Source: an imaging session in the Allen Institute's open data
# A motor cortex neuron that fired late, in company, and did not improve

For twenty minutes, one excitatory neuron in a mouse's motor cortex decided whether the animal got water. Mice in this task usually learn within minutes to drive the chosen cell harder. This one did not, and the session shows what the circuit does when control stays mediocre.

The neuron ignored the signal that started each trial. It tended to burst many seconds later, usually together with a group of other cells, some of which had already fired with it before the task began. The group's activity died away as the mouse drank, and different cells came on. The strongest responder to the start of a trial answered mainly when the previous trial had paid, and it faded as the session went on, while the neuron that earned the water held steady.

## The circuit and the task

Layer 2/3 of primary motor cortex is a recurrent network of excitatory cells that combines sensory and long-range input and passes the result to the deeper output layers. A brain–computer interface makes one of these cells matter by decree. Whatever the mouse does to get its reward must pass through that cell, called the conditioned neuron.

The mouse was a head-fixed, year-old female whose excitatory neurons made the slow calcium indicator GCaMP6s. Twenty-four hand-picked cells, about 125 µm deep, were followed at 19 frames per second. Activity is given here as percent brightening over a cell's resting fluorescence. Except for the conditioned neuron's bursts, the background glow shared by all cells has been subtracted.

Each trial began with a water spout withdrawing and, 0.18 s later, a tone. Whenever the conditioned neuron was brighter than a threshold, the spout stepped closer, and faster the brighter the cell. Eleven steps, about 6 mm, within ten seconds let the mouse lick for water. The next trial waited until the neuron had been quiet for half a second. Unusually, every trial also ended with about 2.5 s of blue light, logged as photostimulation, during which imaging was blanked. The records do not say what the light was meant to act on, or how much training the mouse had had.

In the published version of the task, the conditioned neuron's activity rose on average 2.2-fold by the fortieth trial, while most surrounding cells changed little (Daie and colleagues, 2026, bioRxiv preprint). That is the yardstick for what follows.

## The conditioned neuron bursts late and gets no better

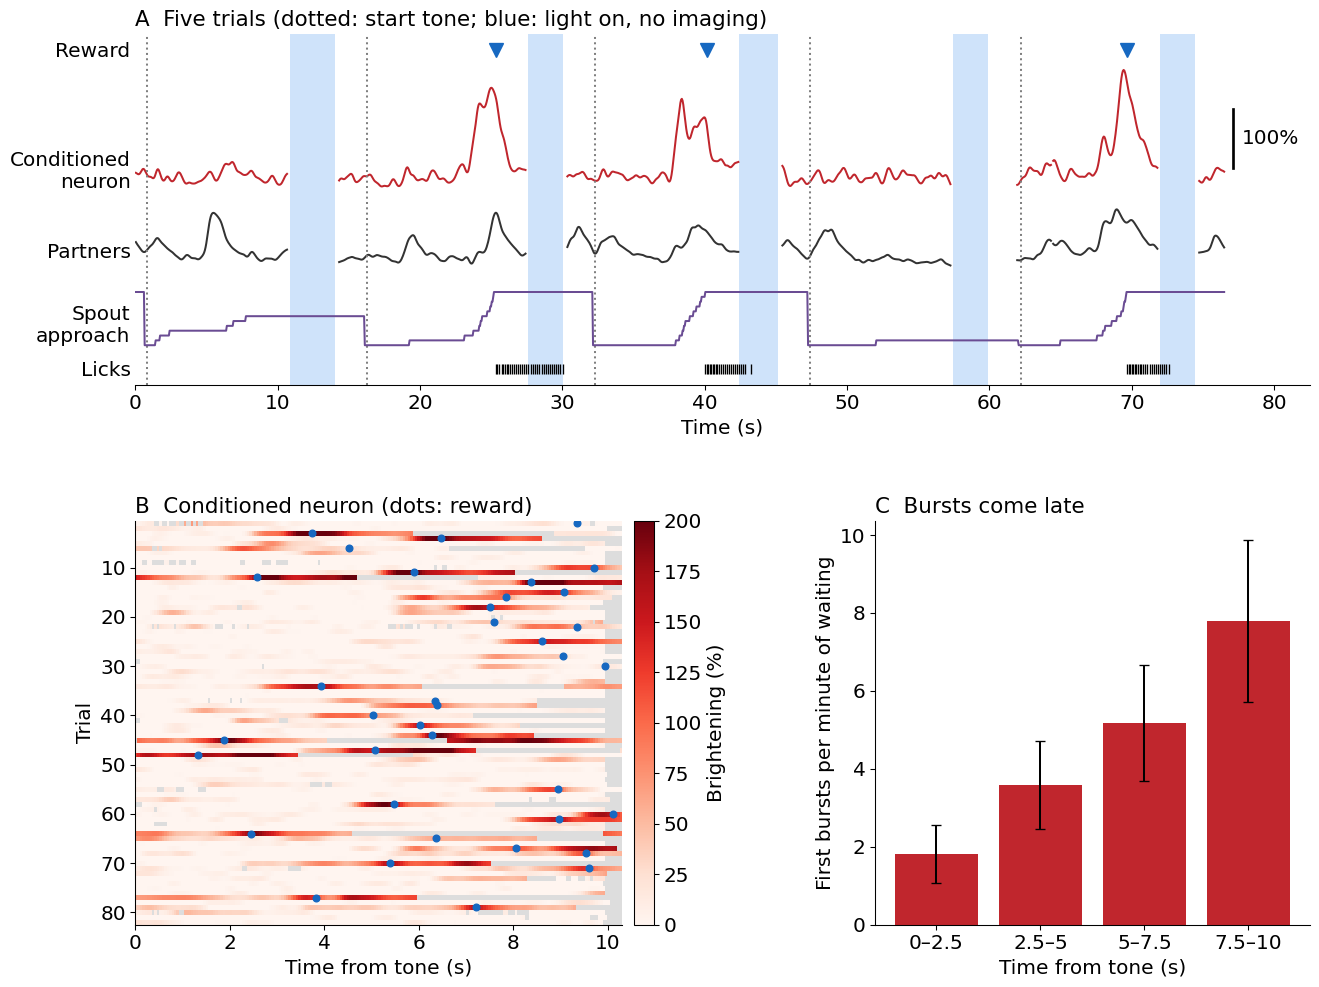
The neuron worked in bursts, meaning rises of more than 70%, with a typical peak of 145%. It reached burst level on 36 of the 37 rewarded trials and on only 9 of the 45 misses. Water typically came 1.1 s after a burst began, and about three quarters of the spout's steps fell in the last two seconds of its approach.

The start of a trial drew no detectable response from this cell: its mean change was 0 ± 3%. That much is expected, because experimenters in this task choose cells with weak start responses. Less expected was that bursts seemed to grow more likely as the trial wore on. In trials where it had not yet fired, it burst at a rate of 1.8 per minute during the first 2.5 s, then 3.6, 5.2 and finally 7.8 per minute in the last 2.5 s (42 bursts, p < 0.05; in the figure, error bars are standard errors and grey marks gaps in imaging).

The climb is fragile. It held for larger bursts but was not significant when smaller events were included. It also depends on a quiet start. On five trials the cell was already bursting by the time the tone sounded, and counting these lifts the first rate to about 4 per minute and leaves no significant trend.

If the ramp is real, two mechanisms could produce it. The drive to the cell might build with elapsed time, as a kind of urgency. Or the spout might provoke it. About a fifth of the spout's steps occurred with the neuron essentially at rest, because measurement noise crossed the threshold, and the spout had typically crept three steps before a burst. A nearing spout could prompt the mouse to act, which would fire the neuron and pull the spout the rest of the way. Spout position and elapsed time predicted bursts about equally well, so the session cannot choose between them.

Nothing improved. The neuron earned 20 rewards in the first 41 trials and 17 in the last 41. The median wait for water, 6.5 s, showed no trend. The cell produced 31 bursts in the first half and 23 in the second. Its brightening in the second before reward averaged 88% in the first half and 95% in the second.

The apparatus was a moving target. Resting fluorescence across the cells dimmed by about 18%, and the threshold was adjusted three times. It stood about 50% above the neuron's resting level early on, 30% at mid-session and 50% again at the end, averaging 42% in the first half and 41% in the second. Judged against a fixed threshold, the neuron still made no progress, so a changing task does not explain the flat performance.

## The bursts belong to a group

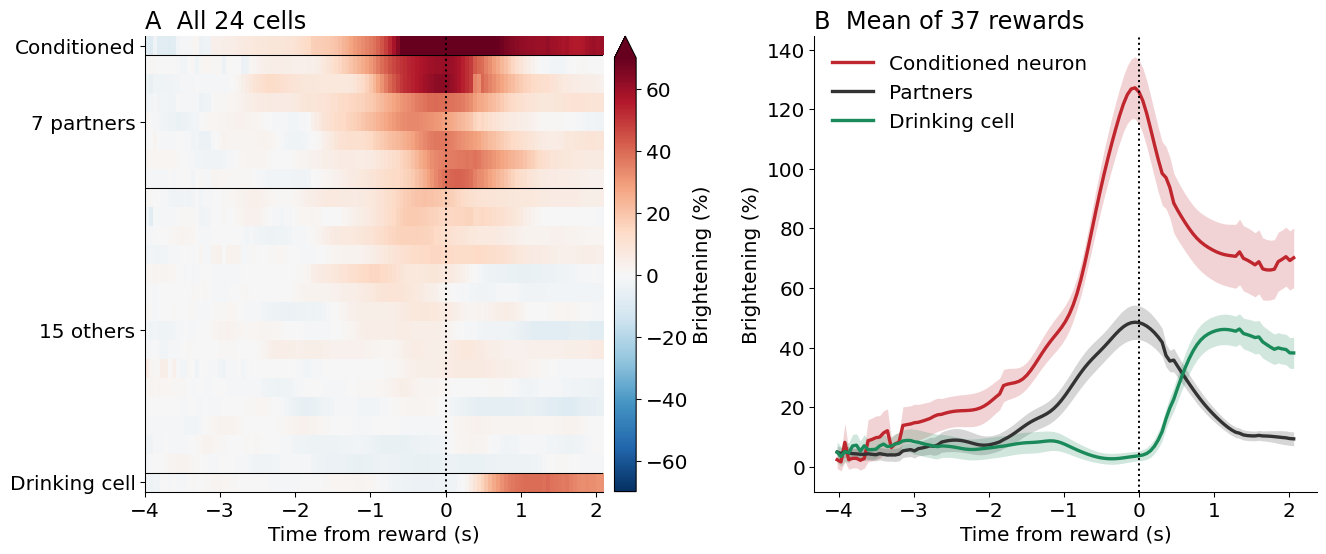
In the second before water, the conditioned neuron rose by 78% over its level a few seconds earlier, more than any other cell. But seven of the other 23 cells clearly rose with it, by 19 to 52%, and three more did so weakly. I will call the seven its partners. Background glow rose by only 9%, and the partners still stood out when half as much again was subtracted. The cells that rose most on odd-numbered rewards also rose most on even-numbered ones (r = 0.81).

The bond was lopsided. Of the neuron's 43 bursts during trials, 31 (72%) came within a second of a partner event, a rise of the group's mean above 25%. Chance would give 30%. Yet only 33 of the 81 partner events during trials (41%) included a burst of the conditioned neuron. The group often fired without the one cell that could earn anything. When both fired, they typically rose within 0.3 s of each other, with no reliable leader.

Partner events in the first two seconds of a trial brought the conditioned neuron along 5 times in 27, whereas later ones did so 28 times in 54. But the early events were also smaller, peaking at about 36% against 51%, and large events were the likelier to include the neuron. Allowing for size, the effect of timing was no longer secure (p = 0.12). The neuron may simply need a stronger shared drive than the start of a trial supplied.

The likeliest source of the shared drive is a body movement. Partner activity went with a sideways shift of the brain of about 1 µm (r = 0.44, against at most 0.11 with the times scrambled), the kind of shift a moving animal produces. The shift itself is unlikely to have created the signals. It is small beside a cell body, changes in depth were unrelated to activity, and the events decayed slowly as calcium signals do. Nor were the partners simply sensing the spout, since 17 of their 81 events began with no spout movement in the preceding second.

Uninstructed movements are known to modulate neurons in many brain areas (Wang and colleagues, 2025, Nature Neuroscience). My guess is that this mouse made a family of movements, all of which engaged the partners and only some of which engaged the conditioned neuron. No video was available to check.

## Part of the group fired together before the task

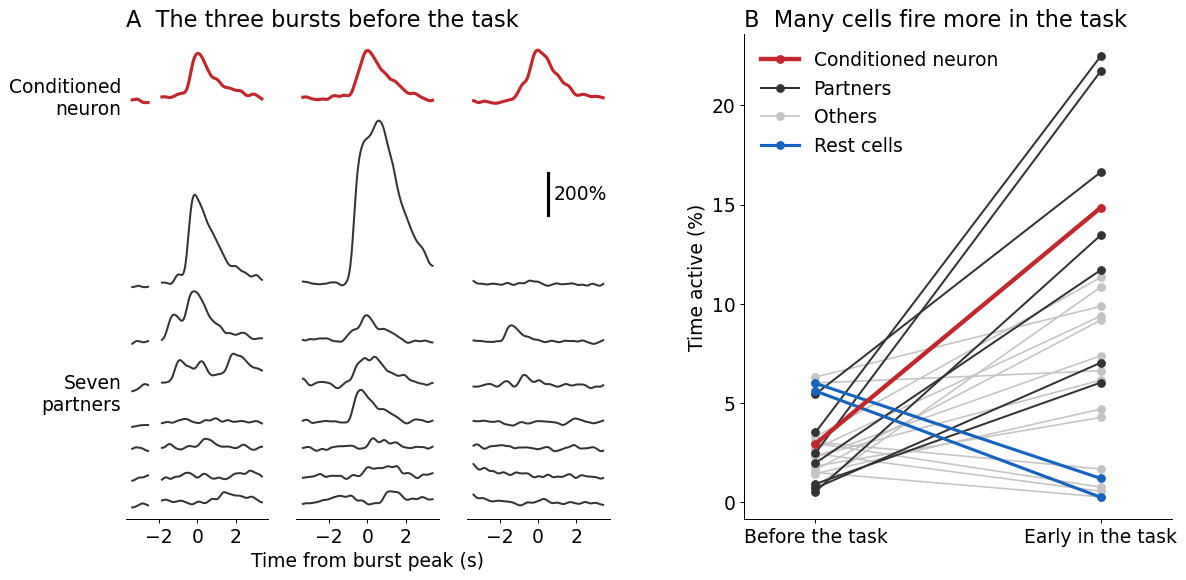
In about five minutes of imaging before the task, the conditioned neuron burst three times. Two of those bursts coincided with large partner events. Three of the seven partners joined both strongly and a fourth joined one, as did a few cells outside the group. All three bursts peaked at 230 to 250%, close to the largest the cell ever produced for water, 261%. Three events are thin evidence, but they show that neither the full-sized burst nor some of the company it kept needed this session's rewards.

Once the task began, the group fired far more often. The conditioned neuron went from 0.6 bursts per minute beforehand to about 5 per minute in the first three minutes of trials. Over matched amounts of imaging, the time it spent active, more than 40% above rest, rose from 3% to 15%. The partners rose by a similar factor, from 2% to 14%, and eight other cells at least doubled their active time.

Two cells clearly went the other way. These rest cells were among the most active before the task, each about 6% of the time, and dropped to 1.2% and 0.3% once trials began (p < 0.01 for each).

A change that is immediate, shared by many cells and opposite in a few looks like a change of behavioural state. In the deep layers of motor cortex, movement suppresses some neurons and excites others, the latter through noradrenaline (Schiemann and colleagues, 2015, Cell Reports). Something similar may operate here. Comparing the conditioned neuron at rest and early in the task would have suggested strong learning, when its partners, which controlled nothing, had gained just as much.

## Different cells are active during and after drinking

The mouse licked at seven to eight per second after each reward, typically for about four seconds. The partners fell quiet as this began, as the second figure shows. Between 1.2 and 2.1 s after reward, their signal had fallen to 21% of its value at reward. Water was not needed for this: after 23 large partner events that won nothing, the signal fell about as far, to 25%. The events seem simply to have run their course, and licking did not sustain them.

The conditioned neuron parted from them at this point. On average it kept 55% of its signal, settling on a plateau after about half of the rewards. Its three bursts before the task had decayed to 22 to 24% over the same interval, and its unrewarded bursts in the task to 25%. The slowness of the indicator is therefore an unlikely explanation: the cell probably often kept firing during drinking. It may receive two drives, one shared with its partners and one tied to consumption.

Just one of the 24 cells was clearly switched on by reward. This drinking cell stayed flat through the conditioned neuron's burst, then rose by 39%, reaching half its peak 0.5 s after the water. Its response was the same size in both halves of the session. It was no simple lick counter. It responded on 26 of 37 rewards and hardly at all on the rest, although the mouse licked equally in both cases, about 16 or 17 times in the first 2.2 s. Swallowing, posture or taste are candidates.

A further cell came on later still. It was nearly quiet during early drinking (8%) but stood 33% above rest five to six seconds after reward, compared with 3% at the matching point after misses (p = 0.002). It reached 39% when licking had already ended and less than 10% on the six trials when licking continued. One of the partners also returned at this time, to 26%. This handful of cells therefore marks out the approach, the drinking and the aftermath, probably because each phase involves different movements and sensations.

## A start response that depends on the last trial

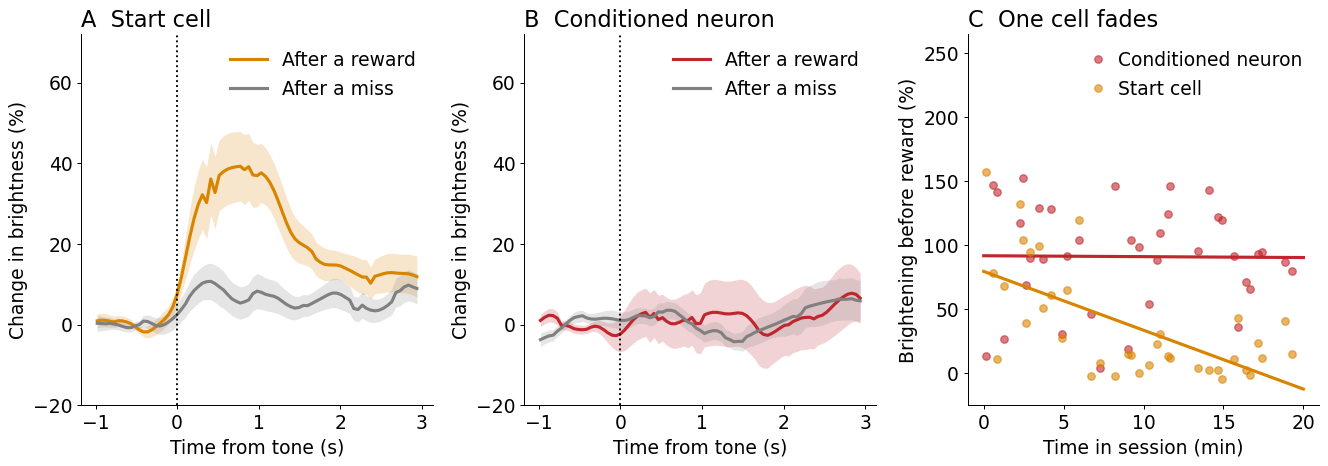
About three of the 24 cells responded reliably to the start of a trial. The strongest, one of the partners, reached half its peak about 0.15 s after the tone. This start cell brightened by 34% when the previous trial had been rewarded and by only 7% after a miss (33 and 41 trials, p = 0.0003). The difference was present in both halves of the session, though small in the second. It was the only cell in which the dependence was statistically secure, but the background glow showed it too (6% against 1%, p = 0.002), so it probably extends to the surrounding tissue.

The reward lay about seven seconds in the past by then, and the last lick about three. The cell had returned close to rest in between, so its own lingering calcium was not the cause. Something about the previous trial changed how it answered the next.

That something need not be memory. After a reward the spout withdraws from right beside the mouth, and after a miss from farther away, so the mouse gets a different stimulus. Among trials that followed misses, the response did not grow with the distance the spout withdrew (rank correlation −0.14), which argues against a simple readout of spout travel. A response to losing a spout within reach, or a boost from arousal after reward, would both fit.

Either way, the signal brought the mouse no evident benefit. Its size did not predict success, and the conditioned neuron was unresponsive at the start of trials after either outcome. Rewarded trials were followed by another reward 35% of the time and misses 52% of the time, a difference within chance.

## The partners fade while the conditioned neuron holds

Most cells kept their roles. The pattern of pre-reward activity across cells was similar in the two halves of the session (r = 0.65), and the conditioned neuron's correlation with its partners barely moved, from 0.47 to 0.43.

The clearest change was in the start cell. Its brightening before reward fell from 57% in the first half to 14% in the second (trend p = 0.0002), with most of the drop around the sixth minute, shortly after the threshold was first lowered. Its start response after rewarded trials fell from 48% to 18%. The cell had not simply slipped out of view. Its resting fluorescence dimmed by 19%, about the same as the others, and it still produced events of up to 133% in the second half. It produced far fewer of them, 22 against 57, though they were also somewhat smaller.

The partners as a group declined too, their average activity falling by nearly half, from 10.4% to 5.7%. They were busiest in the first five minutes and showed no further trend after that. Eight moderately active cells outside the group also fell, by about 30%. The conditioned neuron's average showed no trend. It thus became more prominent within its group without becoming any stronger.

One reading is that reward protected the one useful cell while unneeded activity was pruned. But the drinking cell and one partner held steady too, which also argues against a uniform loss of signal from dimming. And the conditioned neuron's steadiness before reward is partly guaranteed, since reward required it to fire. A duller reading is that the mouse calmed down or became less thirsty. With an early, widespread decline and no gain in performance, I favour habituation.

## The blue light leaves little immediate trace

The cells could not be seen while the light was on, but the indicator is slow enough that strong firing late in the pulse should still have been visible afterward. Missed trials give the cleanest test, because no drinking intervenes. Just after the light on 38 such trials, the average cell, background included, was 3 ± 2% dimmer than in the seconds before it. No single cell changed reliably beyond the background, and longer pulses had no larger effect. Among 15 similar pulses before the task, two were followed at once by partner activity, perhaps because the mouse stirred.

The light therefore did not strongly excite these cells. It could have silenced them briefly, or acted on plasticity without changing firing. Because every trial had light, this session cannot show whether it was the reason learning failed.

## What this session suggests

In this one mouse, the conditioned neuron was a part-time member of a probably movement-related group, some of which already fired together beforehand. Starting the task made the whole group fire more often, and that was enough to win water on 45% of trials. The neuron could have done better by joining more of the group's events, or by bursting earlier in the trial. Over 82 trials it showed no clear sign of either.

